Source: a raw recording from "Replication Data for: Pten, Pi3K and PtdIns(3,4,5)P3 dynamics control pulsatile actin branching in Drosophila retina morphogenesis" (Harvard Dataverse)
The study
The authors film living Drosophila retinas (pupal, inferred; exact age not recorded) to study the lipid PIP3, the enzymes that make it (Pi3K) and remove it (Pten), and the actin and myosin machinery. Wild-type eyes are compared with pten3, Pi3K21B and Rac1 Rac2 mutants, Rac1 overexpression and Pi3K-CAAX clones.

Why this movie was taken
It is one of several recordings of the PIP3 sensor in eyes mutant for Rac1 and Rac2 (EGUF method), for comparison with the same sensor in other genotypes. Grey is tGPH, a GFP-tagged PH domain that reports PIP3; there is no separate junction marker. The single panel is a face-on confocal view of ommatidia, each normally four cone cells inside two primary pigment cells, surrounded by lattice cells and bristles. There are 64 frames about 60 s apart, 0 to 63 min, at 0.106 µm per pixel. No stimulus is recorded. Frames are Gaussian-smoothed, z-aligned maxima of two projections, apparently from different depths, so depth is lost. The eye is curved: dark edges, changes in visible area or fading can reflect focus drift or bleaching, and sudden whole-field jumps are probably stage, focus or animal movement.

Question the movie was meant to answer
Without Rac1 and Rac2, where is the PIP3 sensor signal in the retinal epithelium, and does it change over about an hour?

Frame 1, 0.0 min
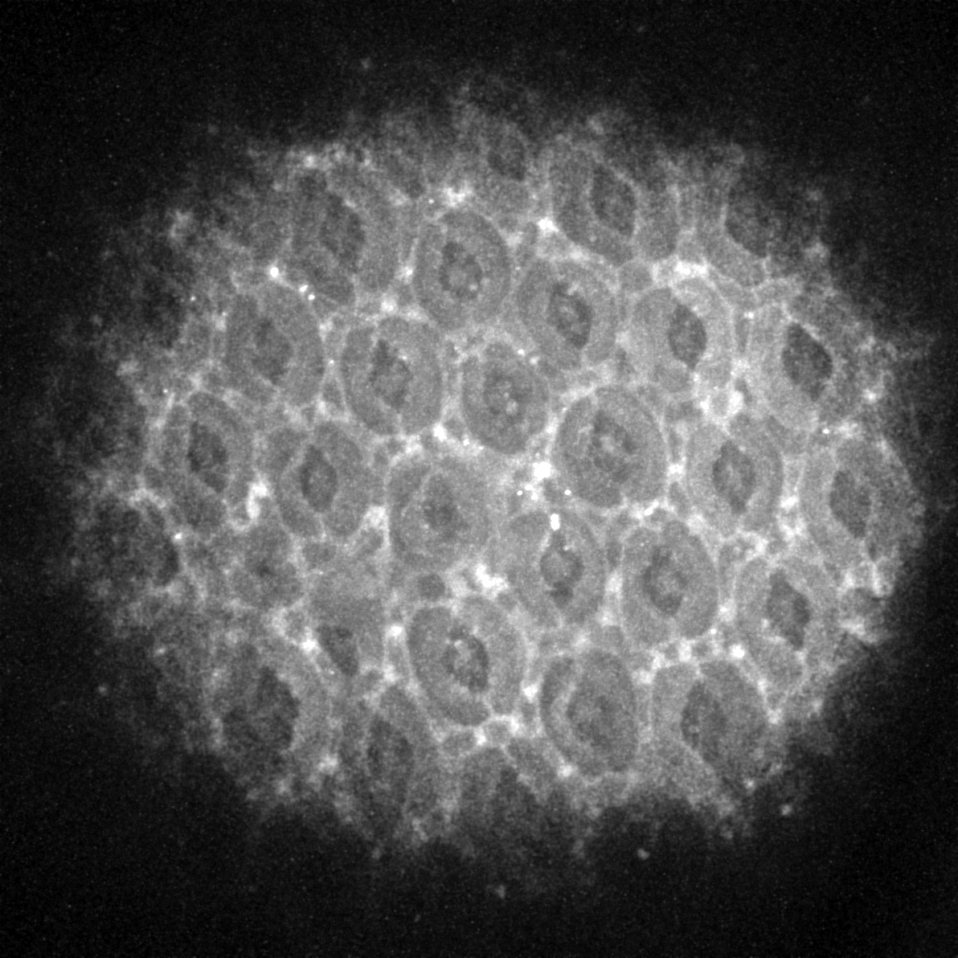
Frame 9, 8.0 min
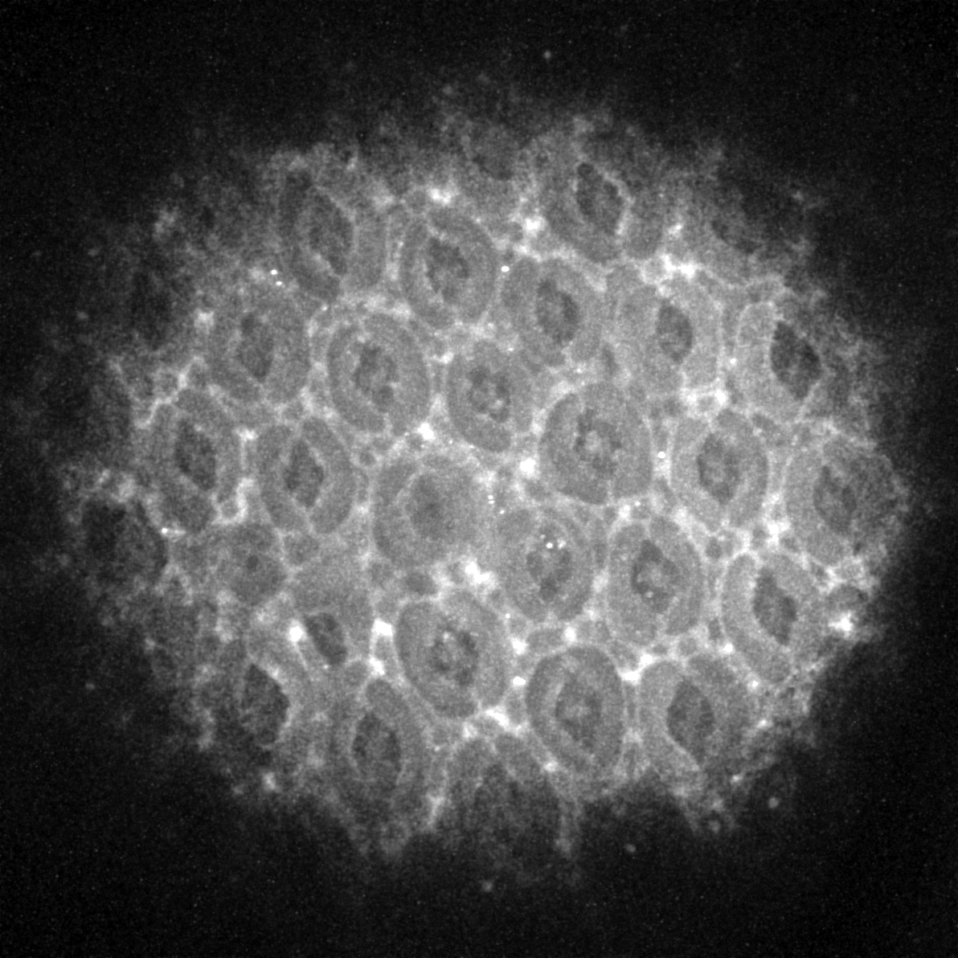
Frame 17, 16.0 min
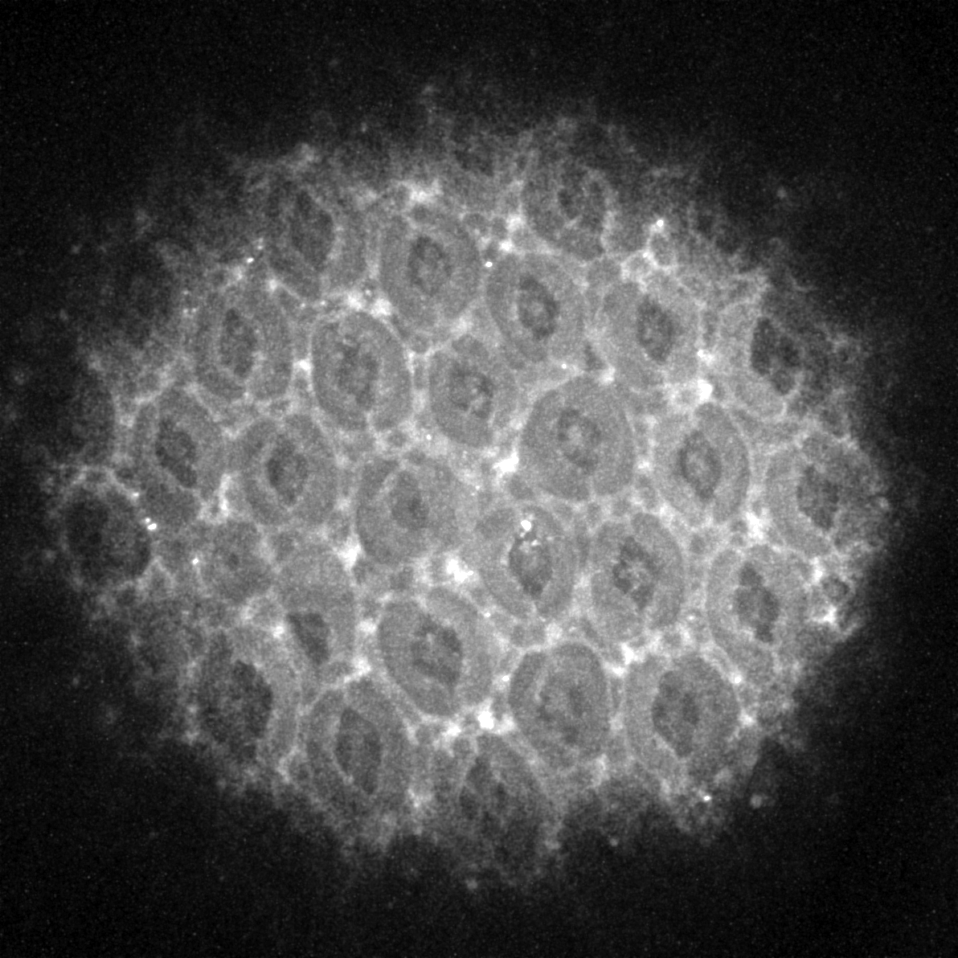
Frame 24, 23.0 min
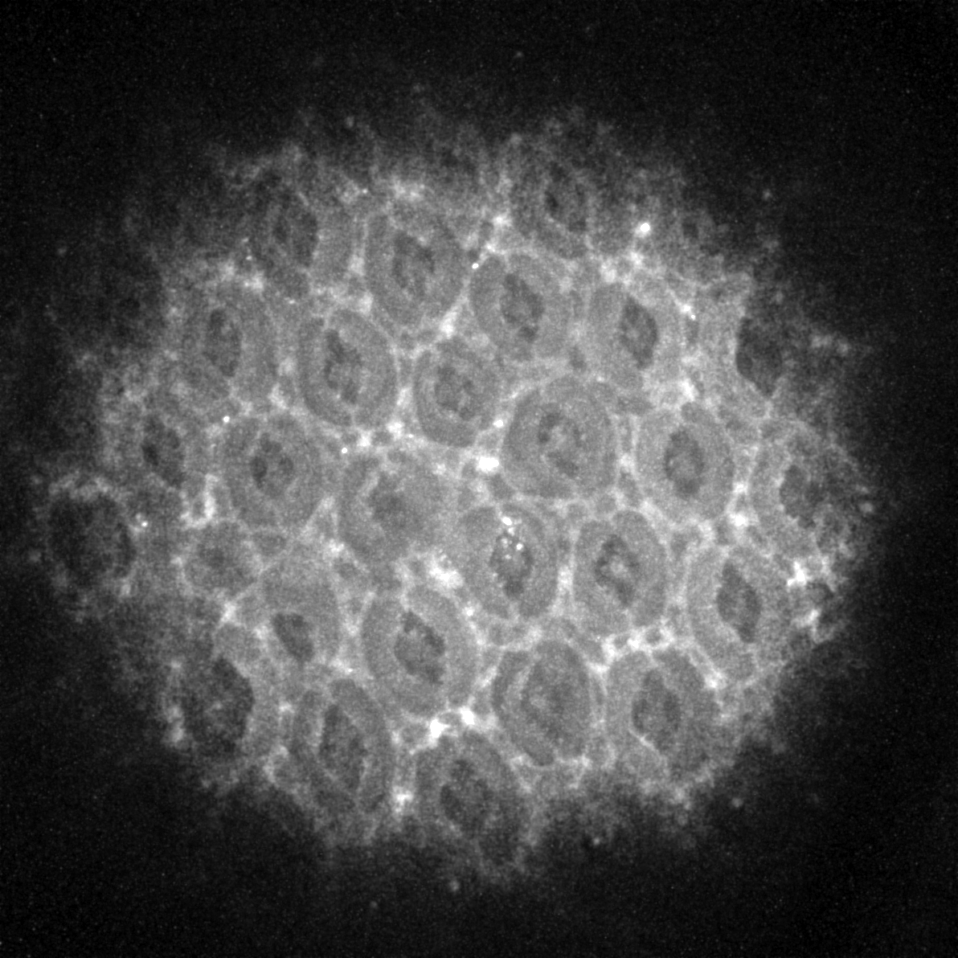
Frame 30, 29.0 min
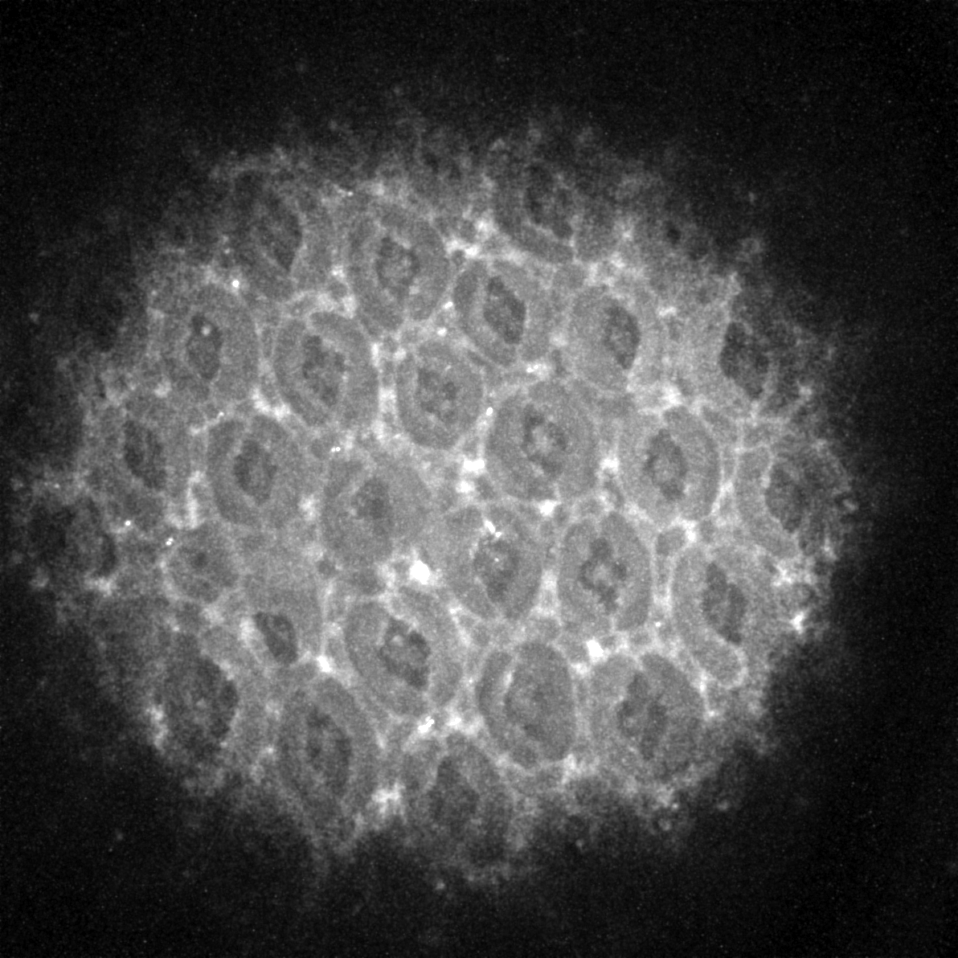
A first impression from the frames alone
Lattice PIP3 sensor episodes recur at the same corners without Rac1 and Rac2, out of step and with no shared period. Seen: one corner is bright at about 0-12, 29-40 and 51-63 min. Another is bright at 0-15 min, dim by 25-35 min and bright from 36 to about 61 min. Neighbours change in opposite directions, so bleaching alone cannot explain it. Earlier notes found site memory of about 5-6 min and no common period. Relighting is slow at one corner (27-29 min) and within about a minute at the other (36 min). Inference: local Pi3K/Pten turnover probably does not need Rac1/Rac2 feedback, and sites may behave as independent excitable or noise-driven spots rather than oscillators. Membrane folding, residual Rac protein or Mtl could also account for it.

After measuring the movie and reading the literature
PIP3 flickering at cell corners without Rac1, Rac2
In three fly eyes mutant for Rac1 and Rac2, a sensor for the lipid PIP3 still brightens and fades at fixed cell corners, mostly out of step with one another; what drives it, and whether it is unchanged from normal eyes, is untested.

What could not be tested comes first. No neutral membrane marker, Pi3K inhibitor, Mtl loss or stage-matched wild type is available here, so the cause of these episodes is open.

The lattice corners of this eye carry bright patches of the PIP3 sensor. The first reader saw two of them brighten and fade repeatedly, out of step, without Rac1 and Rac2. After registration both descriptions hold. One corner peaks at the start, near 36 min and near 62 min. The other fades until 35 min, steps up within a minute and keeps growing for about ten. Across the eye, 57 of 65 corners vary more than every flat control spot. They hold their state for minutes and are uncorrelated, even within 5 um. Global registration alone gives the same traces, and so do unclipped corners. The two named corners are heavily clipped at peaks, so heights are underestimates. Frames are maxima of two depth projections, so movement in depth could contribute, though neighbours changing independently argues against whole-field focus drift.

The same holds in both other Rac1 Rac2 eyes (152/155 and 30/30 corners). Wild type is less clean: 47 of 64 corners in one eye but only 6 of 72 in the other beat their controls. Memory and amplitude overlap between genotypes (5.9, 3.2, 1.9 min against 4.1, 3.4), but so few eyes cannot show equality. In pten3, corners and controls are indistinguishable (0/117).

The stronger words need trimming. Returning to the same corner is expected: 56 of 65 corners have two or more episodes, and plain noise of the same memory gives the same share. No period is shared. Yet plain noise is not a full fit: spectra are somewhat peakier than the null, and 7 of 30 corners in one Rac eye and, without the slowest bins, 22 of 155 in another have a peak where 1.5 and 7.8 were expected. Threshold firing is not supported, because rises and falls are about equally steep, though minute sampling could hide fast rises.

The best explanation is that local corner fluctuation persists without Rac1 and Rac2. That it is Pi3K and Pten turnover is inference. Membrane shape is a real rival: the rim brightens with the corner, and wild-type corners barely follow E-cadherin, but neither excludes vertical folding.

The source paper, known only by title, concerns PIP3 dynamics in this tissue and may already show this; it could not be opened. The nearest paper opened treats PTEN and PIP3 patterns in Dictyostelium; epithelial corners and Rac loss are what differ.

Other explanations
1. Membrane crowding, vertical folding or cell-shape change rather than PIP3: about 30% as a main contributor (can coexist). For: no neutral marker; cell outlines shift around B at 36-47 min. Against: corner and 0.8-2 um rim excess rise together (median r 0.78, slope 1.46), so not lateral concentration of a fixed amount, though folding or blur would also give this; in wild type corner tGPH barely follows E-cadherin (median r 0.09 and 0.13), which is not a neutral membrane marker and was noisy.
2. Excitable threshold spots: about 15%. For: B's one-frame step. Against: step skew -0.05, -0.03, 0.04 in the Rac eyes (wild type -0.15, -0.13; pten3 0.11). One-minute sampling and clipping could hide fast rises.
3. Site-specific, loosely periodic pulsing: about 20%. For: the peaky spectra in Rac movies 4 and 1. Against: 1 of 65 in this movie, and no common period.
4. Focus, drift, bleaching, projection: about 5-10%. Against: uncorrelated near neighbours, quiet controls, global-only registration gives the same traces. For: the frames are a maximum of two depth projections with depth lost, so a patch moving in z could brighten; weak global covariation exists in other movies (0.012 to 0.048, 4 to 12 null SD).
5. Mtl or residual Rac sustains it: about 30% that it matters; not testable here.

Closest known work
Nearest opened: PMC3199247 (keyword passages only), Dictyostelium phosphoinositide and actin patterns. Same: local, self-organised switching of the PIP3/PTEN system; its background cites PTEN patterns that circulate with actin inhibited by latrunculin A, suggesting an actin-independent oscillator. Differs: single amoebae, waves, about 5 min period, no Rac mutant. Left as new relative to it: epithelial corners and Rac1 Rac2 loss.
PMC3737352 (not opened; abstract opening): PIP3 in growth cones and 'waves'. Differs: neurons; no Rac test in what was seen.
Source paper (not opened; no open id found): same tissue, sensor and genotype; it may contain the result.

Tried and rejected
Common period: no shared peak above 2.5 null SD in any movie; site-level peaks in Rac movies 4 and 1 are reported, not dismissed. Synchrony: none in this movie; weak but above the null in Rac 1, Rac 4, wild-type 6 and pten3 (0.012, 0.040, 0.024, 0.048). Registration artefact: rejected in the Rac and wild-type eyes (median r 0.96-0.99). Clipping as the source of memory: rejected here (22 of 65 unclipped corners agree). Stage jump: no excess step. Longer memory as a Rac effect: not repeated (5.9, 3.2, 1.9 min). Pten3 as contrast: unusable (CV 8.6% in corners and controls). First control-spot rule failed in one movie and was relaxed. Pi3K-CAAX movie not opened.

